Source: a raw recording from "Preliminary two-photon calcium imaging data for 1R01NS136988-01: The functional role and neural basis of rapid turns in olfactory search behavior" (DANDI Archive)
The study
In the Drosophila central complex, GLNO neurons relay self-motion information through the paired noduli to the EPG compass neurons, which track heading. The authors imaged left and right GLNO neurons in tethered flying flies during mechanical or visual stimulation simulating rotation at different speeds, to ask how mechanosensation contributes to estimating self-rotation in rapid flight turns (saccades).

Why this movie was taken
It is one of many sessions and was not chosen for what it shows, so it may be uneventful. A 3-day-old female (sub-06; R76E11-Gal4 driving GCaMP7f and tdTomato) had a mechanosensory session. The two noduli lie one above the other; which is the fly's left is not stated. Left panel: GCaMP7f, brighter when calcium rises. Right panel: tdTomato, activity-independent reference, same field. Channels were assigned from their dynamics because the file's labels appear swapped. Stimulus times and wing movements are not in the file. An excerpt of 59.67 s, 157 frames about 0.38 s apart, each averaging 6 raw frames; background subtracted, smoothed, enlarged 4x, fixed contrast per panel. Motion and bleaching are uncorrected; scale unknown; the view may be rotated or mirrored.

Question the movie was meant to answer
Does GLNO calcium in each nodulus change during the mechanosensory session, and how do the two noduli compare?

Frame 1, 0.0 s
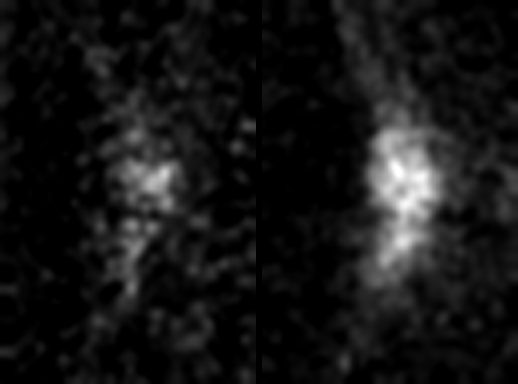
GLNO neurons carry self-motion signals from the lateral accessory lobe and gall into the paired noduli. From other work, their terminals there contact PEN neurons, which push the EPG heading signal around the compass when the fly turns. Because each nodulus feeds one side of this circuit, a difference in activity between the two can encode turn direction, and its size could encode speed. The session asks whether mechanical stimulation simulating rotation, probably sensed by organs such as the antennae or halteres, reaches these terminals.

tdTomato shows where the membrane and cytoplasm of the labelled neurons are: a dense, larger arbor in one nodulus, next to a faint fibre tract that is probably their incoming neurites, and a smaller, dimmer arbor in the other.

At this moment the terminals appear to hold low calcium. GCaMP7f is weak and patchy, strongest in the larger arbor and only faint in the smaller one. That ranking matches tdTomato, so it may reflect how much arbor lies in the imaging plane rather than stronger activity on that side. The speckle is near the noise level and should not be read as individual active boutons. One frame cannot establish a resting baseline or reveal a stimulus; changes relative to tdTomato will be the test.

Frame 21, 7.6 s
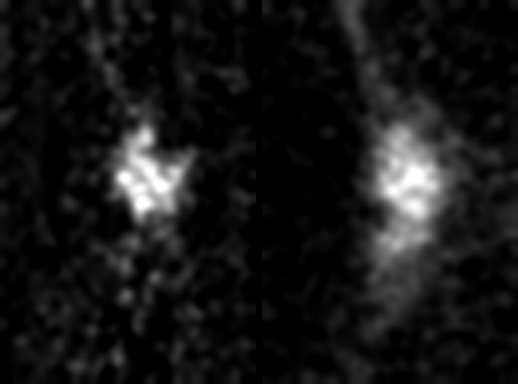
The two noduli are now active at different times. GLNO terminals in the larger arbor fade at first, begin to fill with calcium at about 2.3 s, peak at 3.1 s and stay high to 4.6 s, then lose most of it by 5.0 s. The smaller arbor fills by 5.4 s and clearly leads until 6.5 s, when its partner is near background. The larger arbor rises again from 6.9 s, and by 7.6 s the ranking is fully reversed. tdTomato changes far less than GCaMP7f in both arbors, so movement cannot explain these swings. A small brain shift at 5.0 s just precedes the smaller arbor's rise. The smaller arbor's tdTomato rises and dims slightly along with its calcium, through a focus change or some GCaMP7f light leaking into the reference.

Calcium probably enters through voltage-gated channels during bursts of GLNO firing, and clearance plus GCaMP7f unbinding would allow the fall within about a second. The smaller arbor's lead of over a second shows that arbor size alone does not set the signal. Such alternation would fit opposing turn-direction signals. In walking flies the PEN neurons, which GLNO neurons contact, flip-flop between the noduli with turn direction (PMC5440168). Without stimulus times, spontaneous or flight-related activity remains possible.

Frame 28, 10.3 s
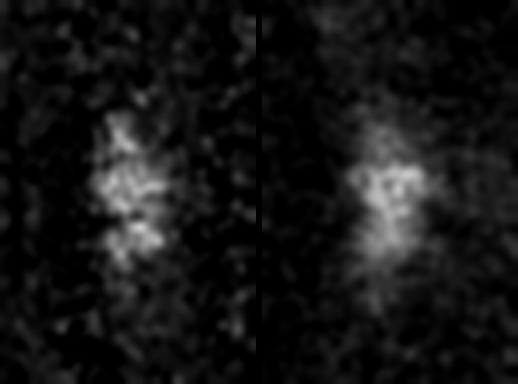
GLNO terminals in the larger arbor hold calcium high from 7.6 to about 9.2 s, then lose about half of it by 9.9 s. With the rise that began at 6.9 s, this makes an episode of nearly 3 s, slightly longer than the one before 5.0 s. Because GCaMP7f can report a fall within a second, the plateau probably means sustained firing rather than slow decay from one burst. Meanwhile the smaller arbor stays near background even though its tdTomato is clear, so its silence is real.

At 10.3 s the smaller arbor gains calcium while its tdTomato dims, a second rise that again follows a fall in its partner. The larger arbor also brightens, so both are moderately active and the alternation is not strict. tdTomato has dimmed and changed shape, with the tract lost, so the brain has moved abruptly; the two-sided signal is therefore less certain. A movement or flight change could itself drive both sides.

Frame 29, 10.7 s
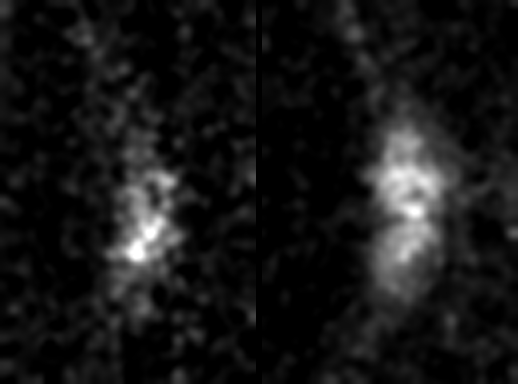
GLNO activity now clearly favours the smaller arbor. Its terminals become about as bright in GCaMP7f as at 5.4 s, while the larger arbor fades to a weak signal. The larger arbor's tdTomato brightens over the same step, so its calcium fall is real and not a loss of focus. The smaller arbor's tdTomato also rises, so refocusing may add to its gain. It is still the dimmer of the two in tdTomato, though, so the reversed GCaMP7f ranking must come from calcium.

Calcium is strongest in the part of the smaller arbor facing its partner, along a strand that tdTomato also marks, so this probably reflects densely packed neurites more than a separately active subregion.

The arbors have shifted back and the tract has returned, confirming brief brain movement at 10.3 s; the apparent two-sided activity then may have been a handover blurred by motion. A second clear smaller-arbor lead favours opposing signals in the two noduli, probably tied to turn direction, but does not identify the stimulus.

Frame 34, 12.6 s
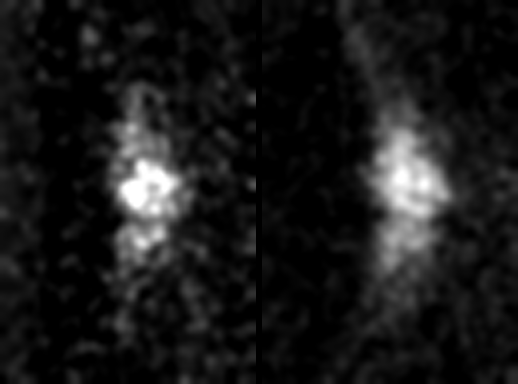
GLNO activity passes from the smaller arbor back to the larger one, through a phase in which both are active. The smaller arbor's terminals hold calcium until about 11.5 s while the larger arbor stays weak, which suggests roughly a second of sustained firing on one side. By 11.9 s the smaller arbor has lost about 40% of its signal and looks diffuse, but is still ahead. At 12.2 s the larger arbor doubles and the smaller one partly rebounds, leaving them equal. By 12.6 s the larger arbor surges to clear dominance while its partner remains moderately active.

tdTomato dims slightly in both arbors at 12.2 s, so better focus cannot explain the joint rise. However, the brain slides back sideways in the same step, so movement may exaggerate the smaller arbor's dip and rebound, and part of its calcium is probably left over from the episode before.

The noduli therefore are not strict on-off opposites. A shared drive, perhaps flight state or arousal, may add to a turn-related difference, but overlap as one side decays and the other fills would look similar.

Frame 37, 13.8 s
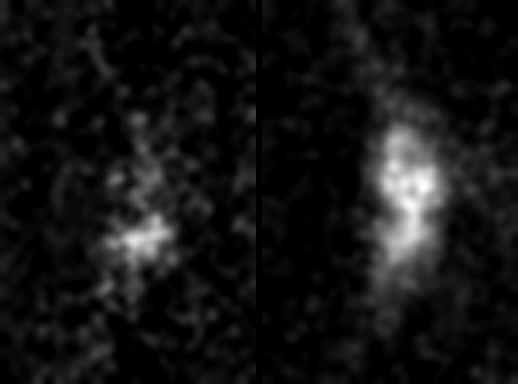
GLNO activity hands over again from the larger arbor to the smaller one, this time in under a second. The larger arbor's terminals stay high in calcium to 13.0 s, while the smaller arbor's moderate signal drops by half. At 13.4 s the larger arbor has lost much of its calcium as the smaller one gains, and by 13.8 s only the smaller arbor is clearly active.

The larger arbor keeps strong tdTomato throughout, so its calcium fall is real. The smaller arbor's tdTomato brightens from 13.4 s, through refocusing or GCaMP7f light leaking into the reference, but this rise is far too small to explain why the ranking reverses.

The overlap at 13.4 s need not mean joint firing: GCaMP7f decaying on one side while rising on the other, averaged within a frame, would look the same. The joint rise at 12.2 s could partly be the same effect. Repeated alternation strengthens the case for opposing turn-direction signals, with larger-arbor episodes starting roughly 5 s apart so far, perhaps following a repeating stimulus.

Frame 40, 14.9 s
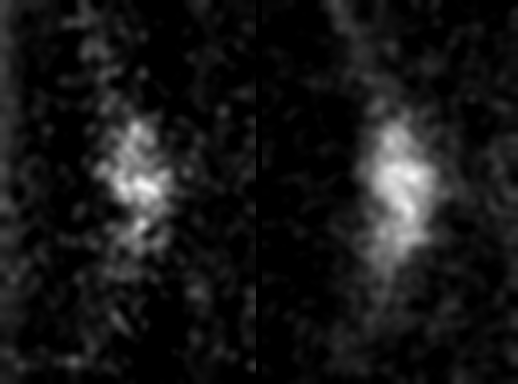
GLNO activity returns to the larger arbor as the smaller side weakens. The smaller arbor's terminals lose about a third of their calcium by 14.2 s, ending an episode of about a second or less, shorter than the one around 10.7-11.5 s. What remains is diffuse and the larger arbor is still low, although tdTomato is strong in both, so overall drive has really dropped for a moment. The larger arbor fills by 14.5 s and stays high at 14.9 s without a matching tdTomato gain, which points to renewed firing.

The smaller arbor keeps a weak to moderate signal through this surge, strongest near its partner at 14.9 s. tdTomato there is blurred and the border between arbors unclear, so some may be spillover. As at 12.2-12.6 s, the fading side is not silent when its partner takes over. Residual calcium could account for that, as could a graded turn signal rather than an on-off switch.

This larger-arbor episode began only about 2 s after the last, so my suggested 5 s rhythm does not hold.

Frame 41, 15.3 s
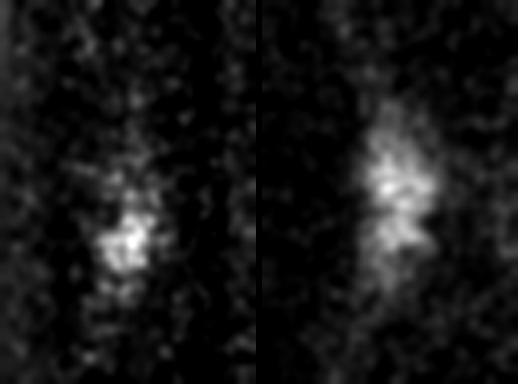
GLNO activity switches from the larger arbor to the smaller one within a single frame step, with no lull between. The smaller arbor's terminals fill with calcium to one of their brightest levels yet, while the larger arbor drops to a weak, patchy signal. tdTomato stays strong in the larger arbor, only slightly dimmer, and changes little overall in the smaller one, so focus does not explain this reversal. The border between arbors is also clear again in tdTomato, placing the calcium in the smaller arbor rather than in spillover. The brain shifts slightly as this happens, in the same direction as at 5.0 and 10.3 s, which were also followed by smaller-arbor leads.

So steep a fall suggests that firing on the larger side stopped abruptly, perhaps through inhibition as the drive reversed. The weak smaller-arbor signal at 14.9 s may have been the start of this rise.

The larger arbor's episode lasted under a second, against nearly 3 s at 6.9-9.6 s, so the alternation has recently been quicker, perhaps reflecting more frequent reversals of the turn signal.

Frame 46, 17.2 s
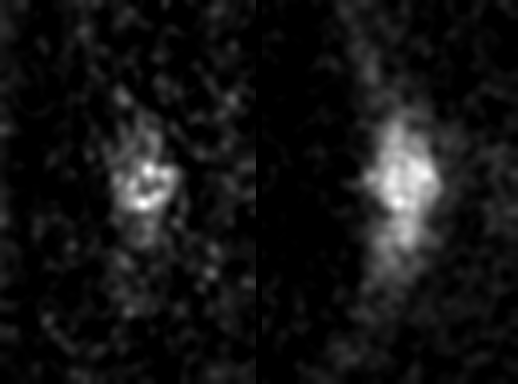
GLNO activity passes from the smaller arbor to the larger one again, this time gradually. The smaller arbor's terminals hold calcium until about 16.1 s, weaken by 16.4 s and are faint by 16.8 s, although tdTomato there remains strong, so the decline is real. The larger arbor gains moderately at 16.8 s and is clearly dominant by 17.2 s. Its tdTomato was already strong before this rise, so calcium entry, probably from renewed firing, explains it better than focus.

The smaller side falls as the larger side rises, with no joint surge like the one at 12.2 s. This fits a turn-related drive that shifts progressively between sides, whereas the abrupt switch at 15.3 s suggested a sudden reversal. GCaMP7f decay could also stretch the handover.

The smaller arbor's episode lasted about a second, much like that at 10.7-11.5 s, so the quicker alternation I suggested at 15.3 s was not sustained. The variable timing could reflect changing stimuli or the fly's own turns.

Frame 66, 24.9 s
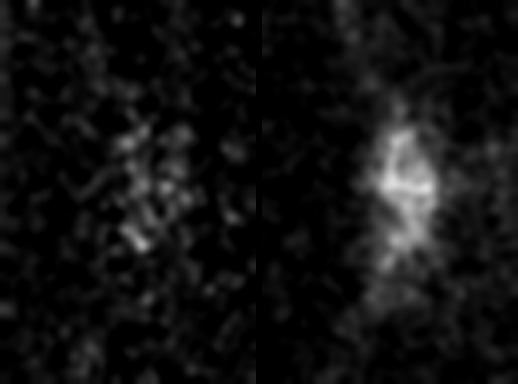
GLNO activity keeps alternating, with a short lull in both noduli partway through. The larger arbor's terminals stay high in calcium from 17.2 to 18.4 s. By 18.7 s they have emptied and the smaller arbor leads, then weakens through 19.5 s. From 19.9 to 21.0 s both are near background. tdTomato remains clear in both arbors, so this low state reflects little calcium rather than lost focus. The drive to both sides has probably weakened for about a second, perhaps between stimuli or turns.

The larger arbor then refills from 21.4 s and peaks at 22.2 s while its partner stays weak. The smaller arbor takes over at 23.0 s and is strong at 23.3 s, when the larger one is near background. At 23.7 s the two are about equal, a handover caught midway, and by 24.1 s the larger arbor has surged again. At 24.9 s both are weak and patchy, and the small bright patch in the smaller arbor is not convincing renewed firing.

Each side thus dominated in turn on both sides of the lull, with episodes of roughly half a second to a second and a half. That fits a turn signal that pauses and resumes.

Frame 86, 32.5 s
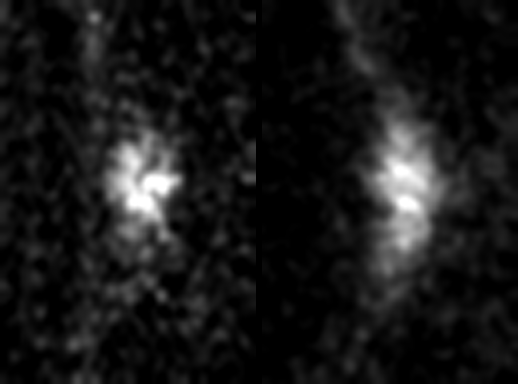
GLNO terminals in both noduli fall into a quiet spell of about 3 s, after which the larger arbor fires in bursts. A brief larger-arbor rise at 25.2 s decays within two frames. From about 26 to 29.1 s calcium stays weak, with only small rises on one side or the other. tdTomato is clear throughout, so a real drop in drive is the best reading. A pause in stimulation, turning or flight could each produce it.

The larger arbor is moderately active at 29.5-29.8 s, surges at 30.6-31.0 s and declines by 31.7 s. At 32.1 s the smaller arbor holds moderate calcium and slightly leads, then at 32.5 s the larger one surges again in a single step. tdTomato changes too little to explain these surges, so firing has probably resumed as separate bursts. Their strength also shows that bleaching did not cause the quiet.

The renewed drive mostly favours one side, as a turn signal would, with one short and modest turn to the other.

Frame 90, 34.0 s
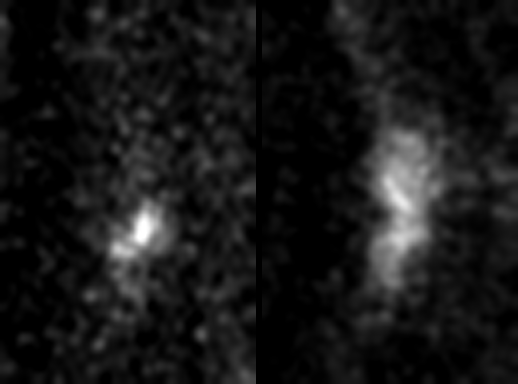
GLNO activity hands over from the larger arbor to the smaller one, a clear return of two-sided alternation. The larger arbor's terminals lose calcium stepwise from 32.5 to 33.7 s. The smaller arbor keeps a weak to moderate signal at 32.9 and 33.3 s, takes a clear lead at 33.7 s and fully dominates at 34.0 s, when its partner is near background.

tdTomato stays strong in the larger arbor until 33.7 s and dims only somewhat at 34.0 s, so its calcium fall is real. The smaller arbor's tdTomato brightens much less than its GCaMP7f, pointing to renewed firing. Calcium is again concentrated on the side facing its partner, as at 10.7 s.

The handover takes over a second, closer to that around 17 s than to the abrupt switch at 15.3 s. GCaMP7f decay may contribute, but a turn-related drive shifting progressively between sides fits well.

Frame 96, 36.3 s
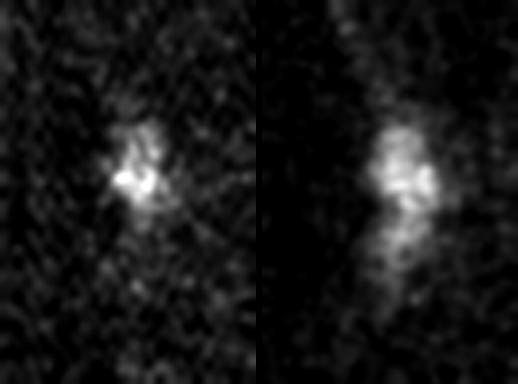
GLNO activity returns from the smaller arbor to the larger one, with the smaller side lingering at a reduced level until the switch completes. The smaller arbor's terminals stay high to 34.4 s, then drop at 34.8 s to roughly 60-70% of that level and hold there to 36.0 s. The larger arbor is near background to 35.2 s and fills step by step, at 35.6 and 36.0 s, without matching tdTomato gains. By 36.3 s it surges and its partner falls to background within one frame step, while still visible in tdTomato.

The smaller arbor shows no new rise as its partner fills, so the overlap at 35.6-36.0 s is a gradual takeover rather than a joint surge. Its steady level is unlike simple GCaMP7f decay, which fell within a second elsewhere, so it probably kept firing more weakly for about a second.

A graded turn signal passing through balance would give this pattern: the losing side is reduced, the gaining side climbs, and the loser then shuts off abruptly, perhaps through inhibition.

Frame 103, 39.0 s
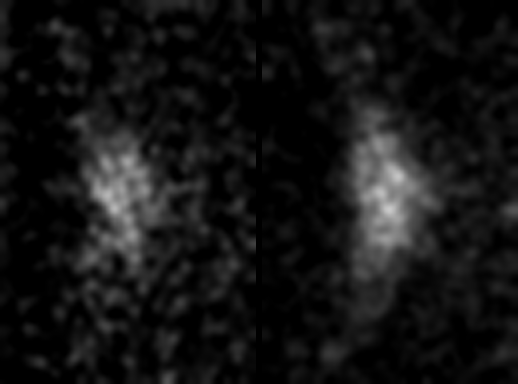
GLNO activity stays on the larger arbor's side for over a second, then subsides and returns weakly in a less clearly one-sided form. The larger arbor's terminals hold high calcium from 36.3 to 37.5 s while the smaller arbor stays near background, which probably means sustained firing, as at 7.6-9.2 s. By 38.3 s the larger arbor has lost most of its signal although tdTomato remains clear, so its drive has dropped.

At 38.6 s the smaller arbor is modestly the brighter, a weak handover at most. At 39.0 s calcium is moderate across the larger arbor and reaches toward its partner. tdTomato dims in both arbors in this step, and total GCaMP7f still rises, so mixing the smaller arbor's signal into the larger by motion does not easily explain it. However, the arbors have shifted abruptly and their border has blurred, as at 10.3 s, so brain movement makes joint activity uncertain. A flight change or body movement could accompany both, but that is a guess.

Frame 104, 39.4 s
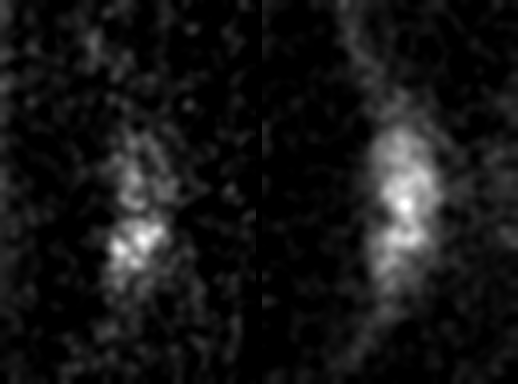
GLNO activity now clearly favours the smaller arbor. Its terminals fill with calcium to one of their brightest levels within one frame step, while the larger arbor falls to a weak, patchy signal. tdTomato brightens in the larger arbor over the same step, so its calcium fall is real. The smaller arbor's tdTomato also rises, so refocusing probably inflates its gain, but it is still the dimmer arbor in tdTomato, so the reversed ranking must come from calcium. The signal is again strongest on the side facing its partner, where tdTomato shows a dense band of neurites.

The border and tract are sharp again, so the brain movement at 39.0 s was brief. The sequence closely repeats 10.3-10.7 s: an abrupt shift with apparently two-sided activity, then smaller-arbor dominance. Lesser shifts in the same direction came with smaller-arbor rises at 5.0-5.4 and 15.3 s. A body movement or turn might accompany these handovers, though several smaller-arbor leads came without one. The weak smaller-arbor lead at 38.6 s may have been an early start to this episode.

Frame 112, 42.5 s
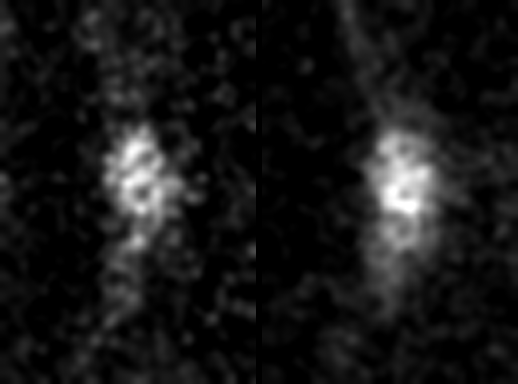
GLNO activity alternates through another full cycle, now with a weaker but sustained smaller-side phase. The smaller arbor's terminals hold calcium to 40.2 s, with the larger one rising in that frame, and by 40.5 s the larger arbor leads. At 40.9 s it is still ahead, with moderate calcium in its partner. From 41.3 to 42.1 s the smaller arbor leads at about two-thirds of its strongest level while the larger one fades, although tdTomato there remains clear. At 42.5 s the larger arbor surges within one frame step. Its tdTomato also brightens while the smaller arbor's dims, so refocusing or GCaMP7f leaking into the reference may contribute, but the calcium gain is much larger.

The smaller arbor's lead came from a rise of its own and from a larger decline in its partner. That fits graded drive to each side, perhaps from a weaker turn signal, rather than an all-or-none switch.

The brain shifts again at 41.3 s, in the same direction as at 10.3 and 39.0 s and in the frame where the smaller arbor takes the lead. This further example supports a link between such movements and smaller-arbor activity, perhaps through a body movement or turn.

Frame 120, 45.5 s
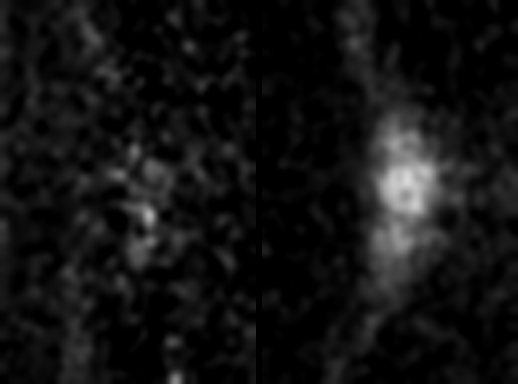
GLNO activity passes from the larger arbor briefly to the smaller one and back, then subsides until both noduli are nearly quiet. The larger arbor's terminals hold high calcium to 43.2 s, with the smaller arbor near background, and lose much of it by 43.6 s while the smaller one rises to the same level. At 44.0 s the smaller arbor leads, strongest in its part facing its partner. By 44.4 s the larger arbor has surged again and its partner has lost half its signal. The larger arbor's tdTomato also brightens, so refocusing may add to this gain, but the opposite change in the smaller arbor points to a real handover.

The larger arbor then fades through 45.1 s, and by 45.5 s both are patchy and near background. tdTomato is somewhat dimmer but still clear in each, so drive has probably dropped on both sides, as in the earlier lulls.

At 44.0 s the tdTomato border blurs, but the arbors are not displaced as they were at 39.0 and 41.3 s. This smaller-side episode, under a second long, therefore came without the abrupt movement that marked those two.

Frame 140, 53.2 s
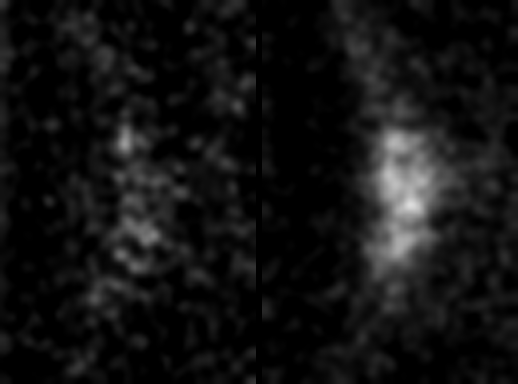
GLNO activity in both noduli runs at a reduced level, with short alternating episodes between lulls. Both are near background until 47.0 s. The smaller arbor then leads alone at 47.4-47.8 s, at about half its strongest level. The larger arbor takes over at 48.6-49.0 s, weakens at 49.3 s and bursts briefly at 50.1 s, almost as strongly as in many earlier surges, with its partner weak. At 50.5 s the two are equal for one frame as the burst decays. Calcium is then low until another modest larger-arbor rise at 52.4 s, and by 53.2 s both are patchy, with the smaller arbor's slight lead too close to noise to count as a handover.

tdTomato stays clear in both arbors, so the lulls reflect reduced drive rather than lost focus. As around 26-29 s, a pause in stimulation, turning or flight could explain them. The burst at 50.1 s shows that bleaching is not the cause.

The alternation thus continues in shorter and mostly weaker episodes, as smaller or rarer turn signals might produce, but this is a guess.

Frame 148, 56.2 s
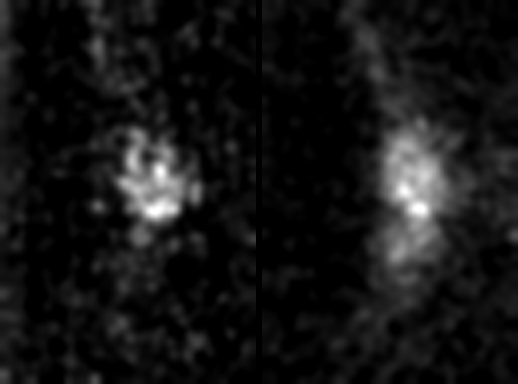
GLNO activity ends a quiet spell with a strong burst on the larger arbor's side. Calcium stays weak and patchy in both noduli to 54.7 s, then the larger arbor's terminals fill within one frame step at 55.1 s. They remain high through 55.8 s and are brighter at 56.2 s, so firing is probably sustained for about a second. The larger arbor's tdTomato was already strong and gains little, so neither focus nor movement explains the surge. Its strength also shows that bleaching did not cause the preceding quiet.

The smaller arbor stays near background throughout the burst, although tdTomato still shows it clearly. The drive is therefore one-sided from its start, with no sign of a shared rise, as expected if a turn signal recruits one nodulus and leaves the other unrecruited or inhibited.

Earlier lulls ended with larger-arbor activity at 21.4 and 29.5 s, as this one does, but with the smaller arbor at 47.4 s. The direction in which activity resumes is thus not fixed.

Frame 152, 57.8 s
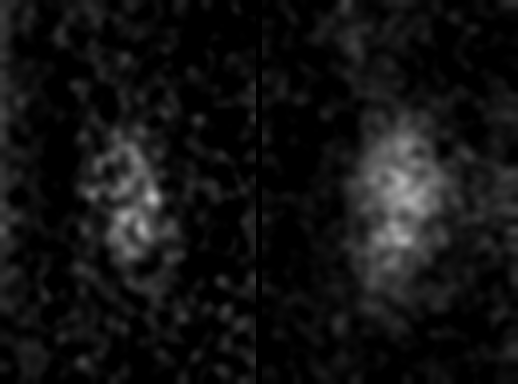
GLNO activity stays on the larger arbor's side until 57.0 s, then falls and becomes two-sided. The larger arbor's terminals remain high in calcium while the smaller arbor is near background. This extends the episode begun at 55.1 s to nearly 2 s without a lapse, among the longer ones but shorter than that at 6.9-9.6 s. At 57.4 s they lose much of their calcium while tdTomato stays strong, so firing has probably slowed or stopped.

By 57.8 s moderate calcium spans both noduli, with a new cluster near the smaller arbor's side facing its partner. tdTomato dims in both rather than brightening to match, which favours a real rise there, perhaps an early handover. However, the arbors have begun to shift and blur and the tract has faded, so brain movement could have mixed the two sides. Similar movements came with handovers to the smaller arbor at 10.3, 39.0 and 41.3 s, which supports a link to body movement but also makes joint firing hard to trust.

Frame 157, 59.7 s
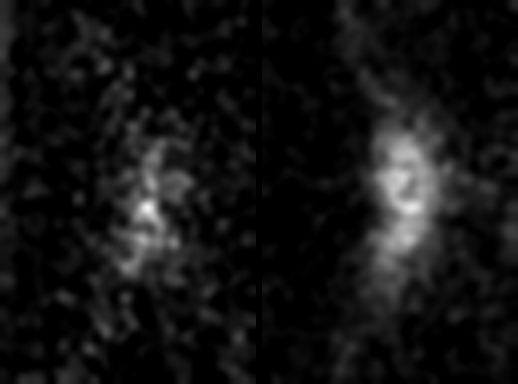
GLNO activity completes its handover to the smaller arbor, which holds calcium for about a second before fading. At 58.1 s calcium still spans both noduli while the brain is displaced abruptly. The smaller arbor then clearly leads from 58.5 to 59.3 s while the larger one is weak to moderate. The smaller arbor's tdTomato also brightens near the shared border at 58.5-58.9 s, so refocusing probably inflates the peak. But its calcium lead persists at 59.3 s after that tdTomato patch dims, and the larger arbor stays strong in tdTomato, so the reversal is real. By 59.7 s the smaller arbor retains only a modest lead, brightest near the border.

The new cluster at 57.8 s was thus probably an early handover. An abrupt shift again precedes a smaller-arbor lead, as at 5.0, 10.3 and 39.0 s, although other smaller-arbor leads came without one.

Across the excerpt, each nodulus's calcium changes repeatedly, mostly in alternation, with overlaps and shared lulls. That fits graded, opposing turn signals, but without stimulus times, mechanosensory drive cannot be separated from the fly's own turns.

